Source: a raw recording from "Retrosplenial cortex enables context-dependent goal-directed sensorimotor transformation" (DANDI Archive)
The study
Thirsty head-fixed mice learn to lick for water within 1 s of a brief deflection of one whisker, but only during one of two background noises, which alternate every 20 trials; licking after a tone is always rewarded. The authors ask how context changes cortical activity from sensation to movement.

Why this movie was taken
It is one of many sessions imaging the left dorsal cortex through the cleared skull, in calcium-indicator mice and calcium-insensitive controls. This awake female carries jRGECO1a (mouse line inferred); brighter means more neuronal population calcium, but blood volume also alters brightness. One dF/F panel, black -1.6% to white +10.9%, relative to each pixel's 25th percentile; no haemodynamic, motion or bleaching correction applied here. Anterior right, lateral up, midline at the bottom; the top right corner is outside the brain. Single cells are not resolved. 200 frames over 29.85 s, 0.15 s each (15 raw frames averaged); 27.8 µm pixels, image enlarged 2x. Brown noise (whisker rewarded): 2.9 s whisker deflection, first lick ~3.4 s, water; 13.2 s no-stimulus trial, first lick ~13.4 s, no water; 25.7 s whisker deflection, no lick response. Other movements are not listed. Approximate atlas positions (x from left, y from top, %): whisker S1 (36,42), whisker S2 (34,26), whisker M1/M2 (70,81), tongue/jaw M1 (74,52), retrosplenial (43,90).

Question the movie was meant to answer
Does dorsal cortical fluorescence change around whisker stimuli, licks and the no-stimulus trial, and if so where, when and for how long?

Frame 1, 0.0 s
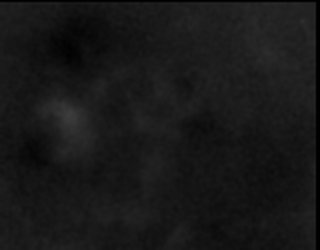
The left dorsal cortex of this mouse is a connected set of sensory, motor and association areas, and jRGECO1a reports the summed calcium of their neurons. When spikes open voltage-gated calcium channels, the indicator brightens, and it fades over hundreds of milliseconds; neuropil contributes heavily, and blood volume can add slower changes. In other work, a whisker deflection reaches contralateral whisker S1 through brainstem and thalamus, then S2 and whisker motor cortex within tens of milliseconds. Licking engages tongue/jaw motor cortex, and movement itself often raises activity widely. Here brown noise makes the whisker worth a lick, so the coming trials test whether sensory input, licking, or both change cortical activity; at 0.15 s per frame, the earliest relay order will be hard to separate.

For now, before any listed stimulus, the cortex is mostly quiet: nearly all areas sit close to their own 25th-percentile baseline, and whisker S1, S2 and the motor areas do not stand out. One posterior patch, behind whisker S1 and probably in visual or neighbouring association cortex, is modestly raised by about 1–2%, flanked by slightly lower regions. This is probably spontaneous local activity, though uncorrected blood volume could contribute; one frame cannot separate them.

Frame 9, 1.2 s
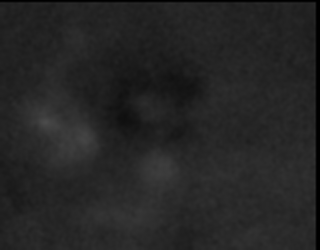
Without any listed stimulus, the posterior cortex keeps changing in local patches, so this is probably spontaneous activity in an awake brain, although unlisted whisking or body movement could also drive it. The patch behind whisker S1 persists to about 0.5 s, when an arc of cortex medial to whisker S1, probably trunk and limb somatosensory cortex, brightens too. By 0.8 s the former patch has fallen below its baseline, and by 1.2 s the posterior region is modestly raised again, with a small focus remaining medial to whisker S1.

Reversals within a few hundred milliseconds are faster than blood volume usually changes, which favours neuronal calcium over the haemodynamic explanation raised earlier. Dips below the 25th-percentile baseline probably reflect brief lulls in ongoing firing. Whisker S1 and its anterior neighbours are now slightly low, while frontal motor cortex stays nearly uniform. Any response to the coming deflection must stand out from these 1–2% fluctuations.

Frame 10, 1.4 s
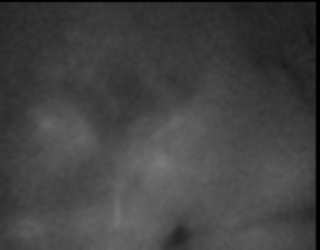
Much of the dorsal cortex becomes more active within about one frame, 1.5 s before the whisker deflection, so this is not a stimulus response. Calcium signal rises by roughly 2–3% across medial cortex, including retrosplenial cortex. It peaks near 4% in the focus medial to whisker S1, probably limb or trunk somatosensory cortex, and extends into the motor areas, which reach about 2%. The posterior patch also climbs, to nearly 3%, and still stands out, while whisker S1 and S2 rise only to about 1.5%.

A rise this fast and widespread, strongest in probable body cortex, suggests that the mouse started an unlisted movement, with motor commands, sensory feedback and arousal recruiting many areas together. A spontaneous brain-state change could look similar. A small midline landmark itself stays near its baseline and looks dark only because the cortex around it has brightened, so it is not evidence of movement. The region outside the brain changes only faintly, so movement remains a guess.

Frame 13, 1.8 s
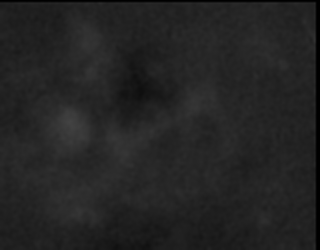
The broad activation is brief: calcium across medial and frontal cortex falls from about 2–4% to near baseline within roughly 0.45 s, still a second before the whisker deflection. That pace fits neurons ceasing to fire together and jRGECO1a clearing, more than blood volume. A burst this short is what a brief unlisted movement or a passing arousal would produce, but no movement is recorded to confirm either.

Areas do not switch off together. At 1.5 s small foci appear in or near whisker S1, near S2 and in cortex just anterior to S1, possibly face or forelimb cortex, perhaps reflecting whisker or face movement. By 1.7 s the clearest remaining activity is an arc medial to whisker S1, and at 1.8 s this too is faint, while cortex anterolateral to whisker S1 has dipped about 1% below baseline, probably a lull or inhibition after the burst.

The patch behind whisker S1 outlasts the burst, staying raised by 1–1.5%, as if its local activity runs independently of the wider event.

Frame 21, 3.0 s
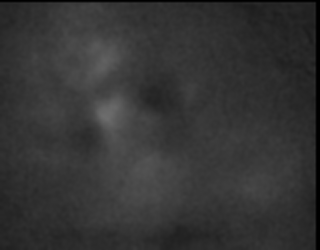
The whisker deflection probably now drives the sensory network. By 3.0 s, jRGECO1a has risen to about 3–4% in a compact focus at whisker S1 and nearly 3% in a separate patch at S2. This fits the thalamus-to-S1 route and S1–S2 connections, but both areas are already raised together, so their order is unresolved.

Activity also reaches about 2% in medial cortex, probably limb or trunk somatosensory cortex, and less in a frontal patch anterior to the whisker M1/M2 atlas position, probably motor cortex. Most other cortex rises by about 1%. All this precedes the first lick by roughly 0.4 s, so licking itself cannot cause it, although whisker movement, arousal or lick preparation could contribute. Tongue/jaw motor cortex does not stand out.

Beforehand, most of the cortex was quiet, while the patch behind whisker S1 swung above and below baseline. It was still low at 2.9 s, when a small focus appeared at whisker S1, perhaps the response beginning. The next jump within 0.15 s favours neuronal calcium over blood volume.

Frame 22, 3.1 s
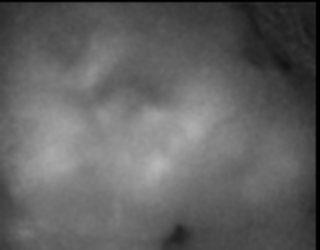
The cortex shifts from a compact sensory response to widespread activation before the first listed lick, so neither water nor licking feedback should be the cause. Within 0.15 s, jRGECO1a rises to roughly 4–6% across much of the cortex, peaking near 7% in medial cortex, probably limb or trunk somatosensory. A second peak lies anteriorly, perhaps in forelimb sensorimotor cortex. The patch behind whisker S1, near 1% a frame ago, reaches about 6%.

Whisker S1 and S2 also rise, to about 5%, but no longer dominate. Frontal cortex, including tongue/jaw motor cortex, joins at about 4% without a distinct focus there. The whisker input has probably been followed by body or whisker movement, arousal and lick preparation, which this frame cannot separate. The pattern resembles the 1.4 s burst but is stronger, and the region outside the brain flickers at the same moment, which supports movement. Brain motion may alter local detail, but neuronal calcium better explains so fast and broad a rise.

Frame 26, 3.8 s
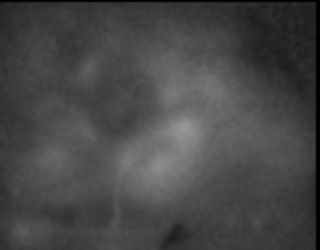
The cortex moves from broad activation to a more selective pattern as licking begins, probably because the whisker input is over and face, tongue and limb circuits take over. Whisker S1 falls early, from about 5% to about 2% by 3.8 s, leaving a quiet island. Meanwhile, medial limb or trunk cortex and its anterior neighbour, probably forelimb cortex, climb on to nearly 8% at 3.3 s, just before the listed lick, so this peak belongs to preparation or movement rather than to oral feedback or water.

Around the first lick (~3.4 s), the strongest activity lies anterolaterally, at about 6% in probable mouth sensorimotor cortex, and by 3.5 s extends through tongue/jaw motor cortex (about 5%) into frontal cortex. Motor commands, oral feedback and perhaps water could all contribute, and the frame timing cannot separate them. This frontal activity then wanes within about 0.3 s, as does the posterior patch; medial and adjacent anterior foci outlast them at about 5–6%, and a small focus remains near S2.

Such different time courses argue against uniform brightening alone. Local inhibition may quiet S1, but indicator decay would look similar. The thin streak near the midline is probably a vessel, so slow vascular change may add to the signal there.

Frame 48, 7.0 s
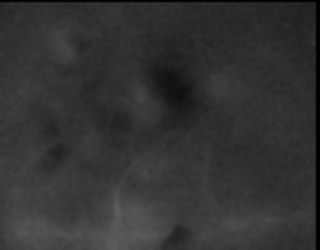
The cortex stays engaged for about three seconds after the first lick, then disengages. Continued licking and drinking probably sustain it, although later licks are not listed and water, body movement and arousal could all contribute.

Activity shifts between areas rather than simply decaying: by 4.3 s the strongest focus is anterior to whisker S1, in probable mouth or forelimb cortex, at about 5%; by 5.4 s it is again medial limb or trunk cortex. Behind whisker S1 the posterior patch dips below baseline at 4.5 s while the motor areas stay active, then recovers to about 3% by 5.3 s, so it still follows its own course. Frontal cortex, including tongue/jaw motor cortex, stays raised by about 2–3%, falls to 1–1.5% at 5.7 s and jumps back to about 2.5% at 5.9 s, when whisker S1 also brightens to about 3%; a fresh movement with whisking could drive this second wave. Otherwise whisker S1 stays lower, so the prolonged activity is not a lingering whisker response.

Between 6.5 and 7.0 s, frontal and whisker areas fall to about 1% or less. The posterior patch holds nearly 3% until 6.9 s before dropping, and the probable mouth/forelimb area dips below baseline, perhaps reflecting reduced drive or inhibition after movement. The midline strip remains raised by about 2–3%; it fades more slowly than the motor areas and contains a bright vessel, so slower vascular change probably contributes there.

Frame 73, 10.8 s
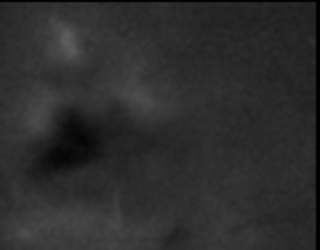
With no listed stimulus, the cortex returns to mostly local, probably spontaneous activity, interrupted by two brief widespread bursts. At 7.8–8.0 s probable limb sensorimotor cortex climbs to about 3%, and tongue/jaw motor and neighbouring frontal cortex to about 1.6%; by 8.2 s they are back at baseline, and medial limb cortex then dips below it. At 9.5 s a similar burst takes medial cortex to 3–4%, whisker S1 to nearly 3% and frontal cortex again to about 1.6%, fading within about 0.3 s. Short unlisted movements or arousal could drive both. Between them frontal cortex lies near baseline, so nothing here looks like sustained licking.

At 7.7 s small foci of about 2% appear in or near whisker S1 without a deflection, perhaps from self-generated whisking. A posterolateral patch, probably auditory cortex, also rises then and again, to about 3%, by 10.8 s.

The patch behind whisker S1, in probable visual or association cortex, swings most: about 3% at 8.2 s, near the display floor (−1.6%) from 8.9 to 9.3 s, partly refilled by 9.5 s, then at the floor over a much wider area from 9.9 to 10.4 s. At 10.5 s it refills to about 1% within one frame, and partly empties again at once. Synchronous lulls in firing, perhaps with local inhibition, best explain such abrupt changes; delayed blood-volume growth may deepen the dips but is too slow to make them.

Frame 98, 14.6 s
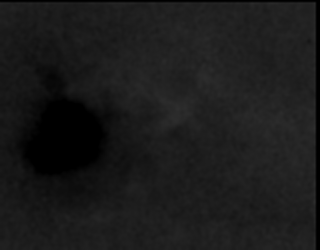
The cortex stays mostly quiet through the no-stimulus trial: the listed first lick at ~13.4 s does not bring the widespread, sustained activation that followed the earlier rewarded lick. Tongue/jaw motor cortex stays within about 0.5% of baseline from 13.2 to 14.0 s. Medial cortex, probably limb or trunk, had reached about 1.5% at 12.5 s and was back at or below baseline by 12.9 s; it rises by about 1% as the lick occurs, drops within one frame, then drifts back to nearly 1% by 14.0 s. Changes this small also come and go without licks, so a link to the lick is possible but not shown. Without whisker input or water, and perhaps with fewer licks, recruitment is apparently weak.

The clearer rise comes earlier, at 11.4 s: probable mouth/forelimb cortex and a posterior patch reach 2–3%, with a weaker frontal extension, and fade by 12.0 s, perhaps after a small movement.

After the trial, at 14.1–14.3 s, most of the cortex sinks about 1% below baseline, and the patch behind whisker S1 falls from slightly raised to below −1.6%, the display floor, across much of posterior cortex. It partly refills at 14.4 s and is silent again by 14.6 s. Such fast, partly local losses favour silenced firing, though blood volume may deepen them.

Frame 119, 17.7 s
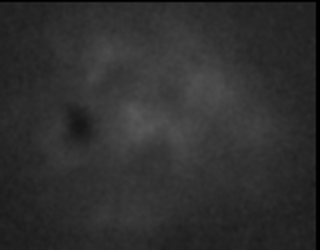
Posterior cortex keeps swinging between active and quiet states without a listed stimulus, then a broader network becomes weakly active. The patch behind whisker S1 rebounds from below −1.6% at 14.6 s to about 2% by 15.0 s, drops back to the display floor by 15.6 s, and is raised by about 1% at 16.2 s. In a calcium-insensitive mouse recorded the same way, this area changes by no more than about 1% between frames, so blood volume alone hardly makes these reversals and synchronous firing and silence are more likely, probably a feature of quiet wakefulness. The swings come at uneven intervals, so they are not a clear rhythm; frames 0.15 s long would also hide the 5-Hz bouts seen in visual and retrosplenial cortex of awake mice by voltage imaging (PMC12894671). A small focus at or just anterior to whisker S1 rises at 15.0 s too, and probable auditory cortex at 15.6 s, so neighbouring areas join at different times.

Frontal and medial cortex sink about 1% below baseline at 16.2 s. Medial limb cortex rises by about 1% for a single frame at 16.8 s, and activity returns posteriorly by 17.1 s. By 17.7 s most of the cortex is raised by about 1%, with foci near 2% medial to whisker S1, near S2 and in probable mouth/forelimb cortex, extending weakly toward tongue/jaw motor cortex. An unlisted movement or arousal probably drives this, while the posterior patch keeps a small low core.

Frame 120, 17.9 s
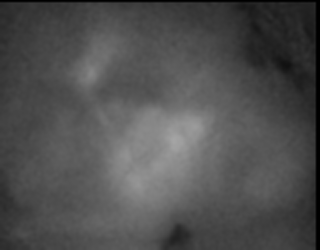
Much of the dorsal cortex switches on together within about 0.15 s, with no listed stimulus or lick, so the weak activity at 17.7 s probably marked the start of an unlisted body movement or arousal. Medial cortex, probably limb and trunk sensorimotor areas, rises most: jRGECO1a there goes from about 1% to 5–6%, with one peak medial to whisker S1 and another further anterior. A separate focus near S2 or auditory cortex reaches about 4–5%, while frontal cortex, including tongue/jaw motor cortex, rises diffusely to 2–3%. Whisker S1 and cortex just lateral to it are relatively spared, so whisker input is unlikely to lead.

The low core behind whisker S1 has vanished, as if the movement or arousal overrides the local lulls of the quiet state.

The pattern resembles the 1.4 and 3.1 s bursts. The region outside the brain flickers as it did at 3.1 s, supporting movement; motion artefact may sharpen local edges, but hardly explains the broad rise.

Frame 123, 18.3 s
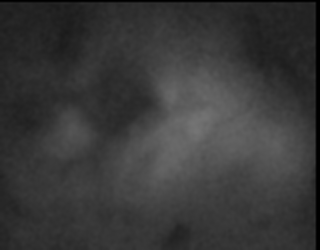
The movement-like burst peaks, then narrows toward anterior cortex, probably as limb and trunk drive ends while forelimb, mouth and frontal circuits stay engaged. At 18.0 s, jRGECO1a in medial sensorimotor cortex reaches about 7%, as a new focus appears just anterior to whisker S1, in probable mouth or forelimb cortex. By 18.3 s the medial peak has roughly halved, and the focus near S2 or auditory cortex, already waning at 18.0 s, has nearly gone. Tongue/jaw motor cortex, which peaked at about 4%, and its frontal neighbours decline less, remaining near 2–3%, so they now stand out; unlisted licking or forelimb movement could explain this, but so could slower decay.

Whisker S1 falls close to baseline, becoming a quiet island as after the first lick, which again separates these bursts from whisker input. Inhibition is possible, but loss of drive would suffice. The patch behind it is falling too but still near 2%, so it stands out beside the quiet island. Such differing decay rates argue against uniform blood-volume or motion effects.

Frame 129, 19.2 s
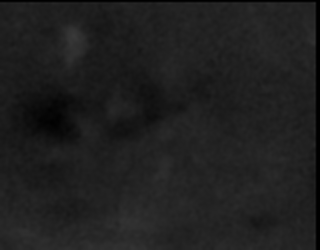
The burst ends and cortex returns to its local, quiet-state fluctuations, probably because the unlisted movement or arousal stops. Frontal cortex, including tongue/jaw motor cortex, drops first, from about 3% to below 1% between 18.3 and 18.6 s. So fast a fall weakens my suggestion that slow decay kept it raised, and argues against sustained licking; once firing stops, jRGECO1a can halve in 0.1–0.2 s in transgenic mice (PMC6181368). Probable forelimb and medial limb sensorimotor cortex instead linger at about 1.5–2% until 19.1 s, perhaps through residual limb drive or feedback, then reach near baseline by 19.2 s. The anterior edge of whisker S1 dips slightly below baseline, probably a lull or inhibition.

The posterior patch behind whisker S1 falls at 18.5 s, recovers to about 1–1.5%, then plunges to near −1.6% within one frame at 19.2 s, while a small focus in probable auditory cortex brightens. This supports synchronous local silencing, with neighbouring areas changing separately.

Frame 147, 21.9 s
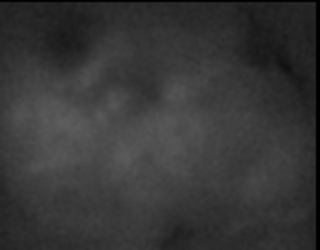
Posterior cortex keeps alternating between firing and silence, then joins a broader activation about 4 s before the next whisker deflection, so no stimulus drives it. Behind whisker S1, jRGECO1a recovers to about 1% by 19.5 s, falls to the display floor (−1.6%) over a wide area at 20.0 s, while a focus in whisker S1 brightens, and partly refills by 20.6 s. A later lull takes a different place: at 21.2–21.3 s it lies along medial cortex, including retrosplenial cortex, while the earlier patch is raised by 1–2%, and by 21.5 s it has moved to a posteromedial spot, probably another part of visual cortex. Several neighbouring populations are therefore involved, not one fixed patch, and their lulls can follow one another across the cortex.

A weak rise peaks at 20.4 s, reaching about 2–3% in whisker S1 and about 2% in probable auditory and retrosplenial cortex, and fades by 20.9 s. From 21.8 s activity spreads; at 21.9 s posterior and medial limb/trunk cortex reach about 2–3%, frontal motor cortex 1–2%, and whisker S1 has a small focus above 2%, while probable auditory cortex drops. Arousal or unlisted movement could recruit these areas, but nothing here separates them. The lulls refill within about 0.5 s, which favours renewed firing over blood volume alone.

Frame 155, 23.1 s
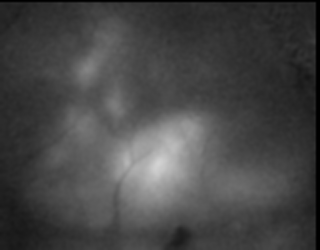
After the weak activation ends, the cortex enters its strongest burst so far, probably an unlisted limb or body movement with whisking and arousal, since the next whisker deflection is still 2.6 s away. By 22.4 s frontal and medial areas have fallen to near baseline, while the patch behind whisker S1 stays at about 2–3%. A weak focus in probable limb sensorimotor cortex, present from 22.4 s, reaches nearly 2% by 22.6 s, then joins a broad rise that starts at 22.8 s and takes limb cortex to about 6% by 22.9 s.

Whisker S1 now brightens too, to about 6%, alongside frontal cortex near whisker M1/M2 (about 3%); self-generated whisking could drive both. By 23.1 s whisker S1 has fallen to about 4% and frontal cortex slightly, while medial limb cortex climbs to 8–9% and the focus near S2 or auditory cortex becomes more distinct. These opposite trends favour neuronal calcium. A branching vessel crossing limb cortex turns dark, which suggests dilation or a small tissue shift.

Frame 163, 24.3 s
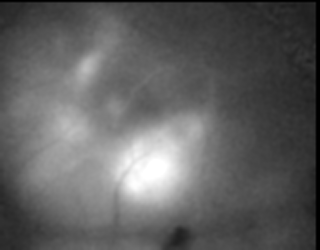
The mouse probably keeps moving its limbs, so the burst turns into sustained, concentrated activation of limb sensorimotor cortex, still 1.4 s before the whisker deflection. After a dip to about 7% at 23.3 s, the medial limb area climbs again and passes the display ceiling (10.9%) by 23.9 s, so its true peak is unknown. Its anterior lobe, perhaps forelimb cortex, strengthens most at 23.9–24.0 s and then eases, while the medial core, perhaps hindlimb, stays near the ceiling. Repeated motor commands and feedback could produce this uneven renewal, and the region outside the brain flickers repeatedly from 23.6 s, which supports movement.

Frontal cortex, including tongue/jaw motor cortex, falls to about 1% by 23.3 s, then rises again to 2–3% at 23.9–24.0 s together with mouth/forelimb cortex (about 4%). This is a brief partial return, so sustained licking is unlikely, though some mouth or forelimb movement is possible. Whisker S1 follows the same course, dropping to about 2–3% and regaining 5–6% at 24.0 s, perhaps with renewed whisking.

Between 24.1 and 24.3 s, posterior cortex, probably visual, jumps from about 3% to 5–7%, perhaps through arousal. Added blood volume usually absorbs light, so it hardly explains these rises, though it may darken the vessel crossing limb cortex.

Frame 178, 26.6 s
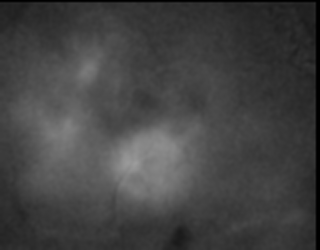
Posterior cortex joins the limb activation, so the whisker deflection at 25.7 s reaches an already strongly active cortex and leaves only a small distinct response. At 24.4–24.5 s the patch behind whisker S1, probably visual or association cortex, jumps from about 7% to above 10%, touching the display ceiling, and whisker S1 reaches about 7%; medial limb cortex exceeds the ceiling from 24.3 to 24.8 s, and again at 25.5–25.8 s. The region outside the brain flickers throughout, so movement probably continues up to and beyond the stimulus.

In the frame after the deflection (25.8 s), whisker S1 brightens from about 4.5% to 6%, and stands out from its surroundings by about 0.5% more, against about 1.5% in the first trial. The timing matches that trial, so a small whisker response is plausible, but similar foci at 24.3 and 25.1 s mean ongoing activity could explain it.

The rest of the cortex rises as well: between 25.5 and 25.8 s the average climbs by about 1%, to the highest level so far, and tongue/jaw motor cortex reaches about 4.4%, near its level at the rewarded lick. Yet no lick is listed, so a raised signal there does not by itself mean licking; movement could account for it. Unlike the first trial, this rise ends at once: by 26.1 s most areas are falling, and by 26.6 s limb cortex is near 5–6% and frontal cortex about 1.5–2%. Perhaps the ongoing movement masked or weakened the whisker signal; in other work, network state strongly shapes sensory responses (PMC9395246). The limb-cortex vessel turns from dark to bright and back, so tissue shift or changing vessel diameter contributes locally.

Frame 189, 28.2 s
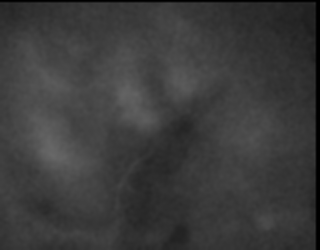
Limb sensorimotor cortex disengages, probably because the long movement ends, and activity passes to posterior cortex. The medial limb area falls from about 5–6% to 2–3% between 26.6 and 26.9 s, fast enough to suggest lost firing, then sinks unevenly toward baseline by 28.2 s. Delayed blood-volume growth after such sustained activation could deepen this slower phase. Part of whisker S1 and probable forelimb cortex dip to around baseline first.

Posterior cortex, probably visual, jumps to about 7% within one frame at 27.3 s, after a focus near S2 or auditory cortex brightens, then decays over about 0.9 s. This is 1.6 s after the whisker deflection, so a direct response is unlikely; the local posterior fluctuations returning, or unlisted visual input, are more plausible. Small foci of 2–3% later appear near whisker S1 and in probable mouth/forelimb cortex, while tongue/jaw motor cortex stays near 1–2%.

The region outside the brain stops flickering after about 26.6 s, just as limb cortex falls, which fits the movement ending then.

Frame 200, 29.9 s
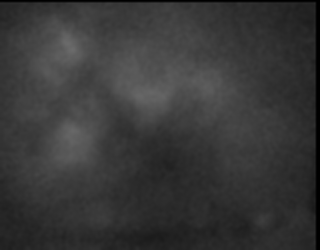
Posterior cortex, probably visual, goes through another burst while limb and frontal circuits stay mostly disengaged, about 3 s after the last whisker deflection and with no listed lick. The patch behind whisker S1 climbs from about 3% to 7% between 28.2 and 28.8 s, then fades in place to about 3% by 29.9 s. A narrower, more lateral focus, in lateral visual or auditory cortex, joins it, perhaps through shared input or local connections. Recurring about 1.5 s after the 27.3 s jump, this resembles the earlier posterior fluctuations, now with stronger peaks, although two bursts do not make a rhythm and unlisted visual input is possible.

Medial limb cortex rises briefly to about 3% at 28.8 s and again at 29.4 s, perhaps with small movements, returning toward baseline each time. Later, cortex at and just anterior to whisker S1, including probable mouth/forelimb cortex, reaches 2–3%, perhaps with self-generated whisking. Tongue/jaw motor cortex varies between about 0.5 and 2%.

Across the recording, fluorescence changed around the first whisker trial and its lick, but comparable bursts without listed events show that internal state and probably movement drive much of it.

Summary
The dorsal cortex links sensory, motor and association areas, and jRGECO1a reports their summed calcium. At rest, posterior cortex behind whisker S1 swung irregularly between activity and silence (e.g. 8.2–10.5, 14.3–16.2 s) while frontal cortex changed much less. The first whisker deflection was followed by compact foci at whisker S1 and S2 (3.0 s), then broad activation (3.1 s) peaking near 8% in limb/forelimb cortex at 3.3 s, before the first lick. Around that lick, mouth and tongue/jaw motor cortex strengthened while whisker S1 quietened. Activity shifted between areas until about 6.5–7.0 s, probably through licking, drinking and movement. The lick without water near 13.4 s brought no comparable response. Broad bursts also arose without listed events at 1.4, 8.0, 9.5, 17.9 and 22.9 s, probably from movement or arousal. The last became sustained limb-cortex activation, at times above the display ceiling (from 23.9 s), joined by posterior cortex above 10% at 24.5 s; it continued through the second deflection and fell by 26.9 s. Posterior bursts returned at 27.3 and 28.8 s.

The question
Partly. Fluorescence changed around the first whisker trial: S1 and S2 by 3.0 s, most of the cortex by 3.1 s, tongue/jaw and frontal cortex most at the lick (3.5 s), then shifting activity for about three seconds. At the no-stimulus lick (13.4 s), only a one-frame medial rise of about 1% appeared, no larger than fluctuations without licks. At the second deflection, S1 gained a small focus in the following frame (25.8 s), but the whole cortex rose by about 1% as well, tongue/jaw motor cortex to about 4.4% without a listed lick, and all fell from 26.0 s. In another recording of this mouse, an unrewarded deflection without a lick raised S1, S2 and frontal cortex by about 2% without activation as strong as at 3.1 s, so the S1–S2 part fits whisker input. With one trial of each kind, unlisted movements and no correction, the movie cannot assign the broad activity to whisker, lick, reward or movement. At 0.15 s per frame it cannot order S1 and S2, and with only brown noise it cannot test context.

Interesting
1. Posterior cortex reversed repeatedly between rises and dips to −1.6% or below (9.9–10.5, 14.3–16.2, 19.2–20.1 s), with lulls also in medial and retrosplenial cortex (21.2 s). A calcium-insensitive mouse changed there by only about 1% per frame, so I am fairly confident this is neuronal. The swings showed no clear period, and these frames would miss 5-Hz bouts known in visual and retrosplenial cortex (PMC12894671). Faster imaging, electrodes, pupil tracking and darkness would test whether this is quiet wakefulness.

2. The second deflection arrived during strong limb and posterior activation, and its distinct S1 rise was about a third of the first. Ongoing movement may weaken or mask whisker input, but satiety, inattention or chance could also explain the missing lick. Confidence is low. Comparing many trials sorted by filmed movement before the stimulus would test it.

3. Whisker S1 became a relatively quiet island while neighbouring limb or mouth cortex stayed active (3.8, 18.3 s), yet joined the 22.9 s burst. Inhibition or absent whisking could explain this. I am confident in the pattern, not its cause. Whisker filming and interneuron recordings would separate these, with calcium-insensitive controls to exclude blood-volume effects.

